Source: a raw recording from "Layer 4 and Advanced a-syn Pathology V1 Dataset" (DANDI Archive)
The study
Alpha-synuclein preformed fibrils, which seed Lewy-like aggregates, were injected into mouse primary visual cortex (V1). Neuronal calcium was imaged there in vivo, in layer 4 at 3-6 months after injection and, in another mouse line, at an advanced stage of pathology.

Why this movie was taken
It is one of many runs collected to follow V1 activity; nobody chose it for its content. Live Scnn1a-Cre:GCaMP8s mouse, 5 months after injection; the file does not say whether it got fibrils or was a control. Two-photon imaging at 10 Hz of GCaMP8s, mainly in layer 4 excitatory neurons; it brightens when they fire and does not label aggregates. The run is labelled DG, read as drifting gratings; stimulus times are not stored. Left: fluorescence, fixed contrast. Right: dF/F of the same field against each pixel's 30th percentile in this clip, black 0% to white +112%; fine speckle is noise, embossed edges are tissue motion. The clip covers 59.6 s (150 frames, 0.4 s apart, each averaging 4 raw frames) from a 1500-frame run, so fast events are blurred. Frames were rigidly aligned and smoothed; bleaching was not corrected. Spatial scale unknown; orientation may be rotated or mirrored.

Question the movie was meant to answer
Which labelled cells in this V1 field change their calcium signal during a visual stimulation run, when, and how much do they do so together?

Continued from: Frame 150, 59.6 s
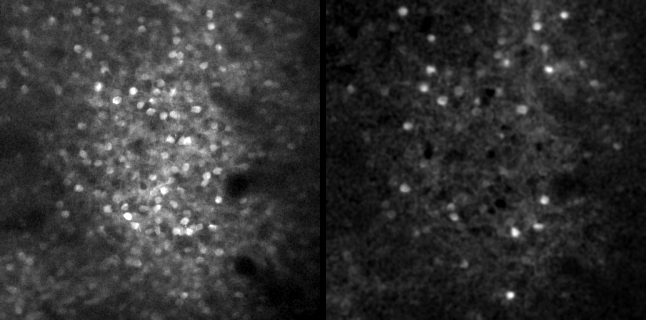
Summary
Layer 4 excitatory neurons in V1 receive thalamic and local input, and GCaMP8s reports their recent firing. In this clip activity stays sparse and changes membership: typically about seven, at most about twenty, of several hundred somata stand clearly above their surroundings. An opening set, including a tight upper-central cluster, gives way by 6 s to upper-field neurons that dominate from 12.4 s and shut down nearly together by 18.8 s. The cluster's ring cell then leads a second active period, joined by the central pair and lower-left neurons, with a core lasting to about 36 s. Shorter, mixed ensembles follow from 38.4 s, and a widespread one forms at 58.0–59.6 s.

Diffuse dendrite and axon signal swings between about 14% below and 22% above baseline, and its strongest rhythm is close to 4 s: troughs recur near 21.2, 25.2, 29.2, 33.2, 37.6, 40.8, 45.2, 49.2, 53.2–54.8 and 57.2 s. Many somata outlast several cycles, so common drive probably combines with cell-specific input and inhibition. Movement blurs the tissue at 16.4–17.2 s and in moments between 48.0 and 51.6 s, but the size of neuropil changes over the clip is unrelated to displacement.

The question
The movie answers most of this. It shows which cells change and when: upper-field neurons at 13.2 s; the central pair, upper-central and lower-left cells at 28.0 s; a weak upper set at 38.8 s; and a mixed set at 59.6 s. The strongest somata reach the +112% display limit, so their peaks are not measured. After neuropil subtraction, a typical pair of active cells is uncorrelated (median near 0, most pairs between −0.5 and 0.7): groups share active periods of seconds, while the population as a whole is not synchronous. The 4-second pacing makes stimulus drive likely, because three other runs labelled drifting gratings, one from this mouse and two from other mice, have their strongest rhythm at the same period and two spontaneous runs do not. Without stimulus times, no single change can be assigned to a grating direction, and unknown treatment rules out any conclusion about alpha-synuclein.

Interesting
1. Shared drive follows a clock of about 4 s, and ensemble membership changes most just after each trough. This probably reflects the grating cycle reaching dendrites and axons; in layer 2/3, neuropil follows gratings more reliably than neighbouring somata do [PMC5519560]. I am fairly sure of the rhythm, moderately sure of its cause. Log stimulus times, change the cycle length or omit gratings.

2. Neurons may alternate between recurring groups. The active pattern at 13.2 s resembles that at 59.6 s (correlation 0.4) and opposes that at 28.0 s (−0.5); the upper-central cluster is active at 0–5 s and again at about 20–36 s. Shared tuning with competition through inhibition could explain this. Confidence is moderate, because a small shift in depth could mimic it. Test with a structural red marker, z-stacks and logged gratings.

3. Some neurons keep firing through several cycles of common drive; the two strong lower-left cells stay high from about 28 to 36 s. Selective thalamic drive, recurrent excitation or arousal could sustain them; locomotion raises excitatory activity in layer 4 as it does in layer 2/3 [PMC5030095]. I am sure of the persistence, not its cause. Compare grating and grey-screen periods while recording pupil and running, with neuropil subtraction and faster sampling.

